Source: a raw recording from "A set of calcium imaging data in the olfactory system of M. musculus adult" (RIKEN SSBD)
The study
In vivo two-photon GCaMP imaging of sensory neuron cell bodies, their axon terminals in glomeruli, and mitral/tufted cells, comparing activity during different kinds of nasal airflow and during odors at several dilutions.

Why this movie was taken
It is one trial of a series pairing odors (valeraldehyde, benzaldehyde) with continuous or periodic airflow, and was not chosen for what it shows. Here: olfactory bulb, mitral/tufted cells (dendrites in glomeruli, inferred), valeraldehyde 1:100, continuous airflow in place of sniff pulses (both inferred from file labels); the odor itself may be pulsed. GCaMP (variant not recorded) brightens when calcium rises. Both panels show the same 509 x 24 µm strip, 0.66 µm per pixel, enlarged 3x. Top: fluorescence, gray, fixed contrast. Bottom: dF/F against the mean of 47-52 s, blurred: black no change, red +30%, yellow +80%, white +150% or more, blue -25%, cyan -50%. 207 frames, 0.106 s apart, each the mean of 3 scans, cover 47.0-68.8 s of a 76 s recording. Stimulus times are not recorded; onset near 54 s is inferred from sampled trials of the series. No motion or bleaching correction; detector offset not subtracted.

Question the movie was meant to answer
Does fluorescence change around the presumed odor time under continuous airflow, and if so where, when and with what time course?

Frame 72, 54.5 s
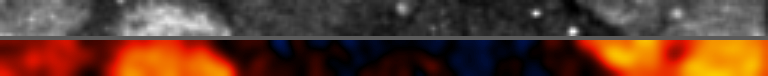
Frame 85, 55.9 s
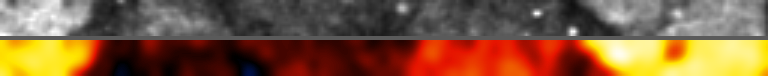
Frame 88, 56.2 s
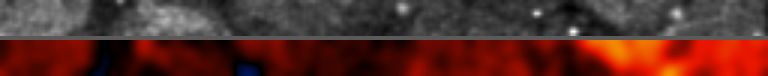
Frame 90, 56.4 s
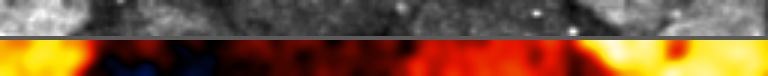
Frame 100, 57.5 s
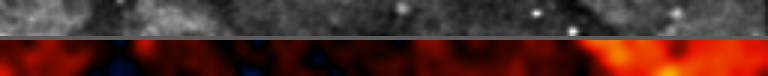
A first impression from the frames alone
A glomerulus starts first and strong, then becomes weak and late within one odor cycle. Seen: at 54.5 s the inner glomerulus (about +45%) is ahead of the outer (about +20%). From the second surge it reaches only about a third of its first peak and rises nearly 0.2 s after the outer (near baseline at 55.9, 56.4 and 58.9 s while the outer is high; it jumps at 57.8 s). Its first response already outlasts the outer one: at 55.0 s it is still strongly elevated while the outer has fallen. Inference: the early part of its response may be lost and a late part spared, rather than the whole response being shifted. Adapted receptor input or inhibition arriving early in each cycle could do this. The stable neighbour argues against a general loss of odor drive.

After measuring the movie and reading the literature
Smell unit loses its early response after one pulse
During a train of odor pulses in steady airflow, one smell-processing unit in a mouse's brain answers the first pulse promptly and strongly but later pulses weakly and almost 0.2 seconds behind its unchanged neighbour, in both trials examined, whereas with sniff-like airflow its timing holds.

What causes this cannot be tested with these movies; what happens can be measured. It concerns one glomerulus in one field of one recording series.

Two neighbouring glomeruli respond to about ten valeraldehyde pulses, 0.60 s apart, in steady airflow. The outer one repeats nearly the same response. The inner one answers the first pulse slightly ahead of it, at +171%, and outlasts it; afterwards it reaches about a third of that and stays near baseline while the outer one rises. In cycles 3-10 it rises 181 ± 12 ms after its neighbour. Measured against the pulse clock, its onset moves from 110 to 332 ms while its offset stays near 540-556 ms. The beginning is lost and the end is kept. This holds in 2 of 2 valeraldehyde/continuous trials, although amplitude falls more gradually in the second.

The processing did not create it. The two glomeruli share scan rows and frame averaging; scaled, smoothed and delayed copies of the neighbour fit poorly; removing the background leaves the delay; movement is negligible. About 17% of the inner glomerulus's pixels hit the display ceiling during the first response, which understates the later loss.

The controls limit the claim. In 2 of 2 periodic-airflow trials the same glomerulus, with the same odor, keeps its timing within about 25 ms and most of its size. In 2 of 2 benzaldehyde/continuous trials it shows a milder version, with onset 133-146 ms later, offset unchanged and amplitude down to about half; another glomerulus (C1) is delayed similarly. So the effect goes with continuous airflow and is graded by odor and glomerulus, rather than belonging to valeraldehyde alone. My earlier reading that benzaldehyde spares the early part was wrong.

The first reader's observation and its inference of a lost early part are confirmed. Of its two proposed causes, neither is shown. Adaptation of the receptor drive is narrowly favoured (about 40%), since it explains the link to continuous airflow and both odors; the nearly fixed offset speaks against simple adaptation and for early inhibition (about 35%). Different odor delivery into the nose is also open.

In print, the nearest paper I opened reports weaker and later mitral/tufted responses with repeated sniffs, by milliseconds. Odor- and glomerulus-specific adaptation of glutamate input is known. The probable source paper could not be opened, and its file label suggests these trials are part of its Figure 8. What may be new is the size of the onset loss and its near absence in periodic airflow, in a single glomerulus with two trials per condition.

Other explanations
1. Inhibition arriving early in each cycle, including presynaptic inhibition of receptor terminals: about 35%. For: early part lost with offset kept; B's silent window coincides with the rise of A and E; A is itself suppressed by benzaldehyde. Against: it must spare the whole first response, and must be absent in periodic airflow although A and E are driven there too. Benzaldehyde also delays B, so the claimed odor specificity is only one of degree.

2. A different odor time course in the nose between airflow conditions: about 15% as the main cause. Could explain the airflow contrast and a longer first pulse, but not A's unchanged timing beside B.

3. Early and late dendrite populations in one glomerulus, only the early one silenced: about 8%. The phase map is uniform over B.

4. Movement, light spill, kinetics, saturation: under 2%, see tests. Three-scan averaging and 0.106 s frames blur both glomeruli equally; A and B share the same scan rows, so they cannot create a 180 ms difference.

Withdrawn from the first version: B's missing post-odor undershoot after valeraldehyde as evidence against adaptation. C1 after benzaldehyde (-8 to -9%) and B after periodic valeraldehyde (-5 to -6%) were strongly driven and show little undershoot too.

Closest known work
Nearest opened: PMC4672005, mitral/tufted spikes in awake mice, sniff 1 against sniff 7: adaptation lowers and delays excitation, more for early responses. Same direction. Differs: delays of about 4-24 ms, natural sniffing, no odor pulses in steady airflow. Left as new here: the size of the onset delay with a fixed offset, and its near absence in periodic airflow.

PMC8059884 (opened): glutamate input to mitral/tufted dendrites adapts, facilitates or is suppressed over inhalations, depending on glomerulus, odor and concentration; calcium largely follows.

PMC8578712 (opened, passages): blocking postsynaptic excitation reduces adaptation, consistent with feedback inhibition.

PMC5890244 (opened, passages): early-activated glomeruli proposed to inhibit later ones; first sniff only.

PMC3610170 and PMC6397952 (opened, passages): sniff-number and odor-history dependence.

PMC6474342 and PMC7406285: not available. Iwata et al. 2017: not openable.

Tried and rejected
Rejected by my own recheck: the statement that benzaldehyde leaves B's early part intact. It rested on lag relative to E, which drifted; on the pulse clock B is delayed in both trials. E itself moves about 30-40 ms later in valeraldehyde/continuous trials and 30-40 ms earlier in benzaldehyde ones, so it is not a perfect clock. The undershoot argument was also dropped.

Against a clean reading: the deconvolved early/late split in 124 is noisy and depends on the decay constant (early 50 ± 36 at 0.08 s, 29 ± 29 at 0.15 s, 7 ± 4 at 0.25 s). The undeconvolved gains replace it. C1 and C2 lag A in valeraldehyde trials under both airflows (C1 by about 90-130 ms, C2 by 63-88 ms), so a lag as such is not unique to B. B's resting level was about 50% higher in 125 than in 124, so percentages are not comparable between them.

Rejected: delayed, smoothed or scaled copy of A; light spill; drift; general loss of odor drive (A stable, E down modestly). Lasting rundown of B is unlikely (strong at every pulse in 126/127; order inferred from file numbers). A check failed and was rerun as a check. Isolated cycles where the peak finder failed were not used.

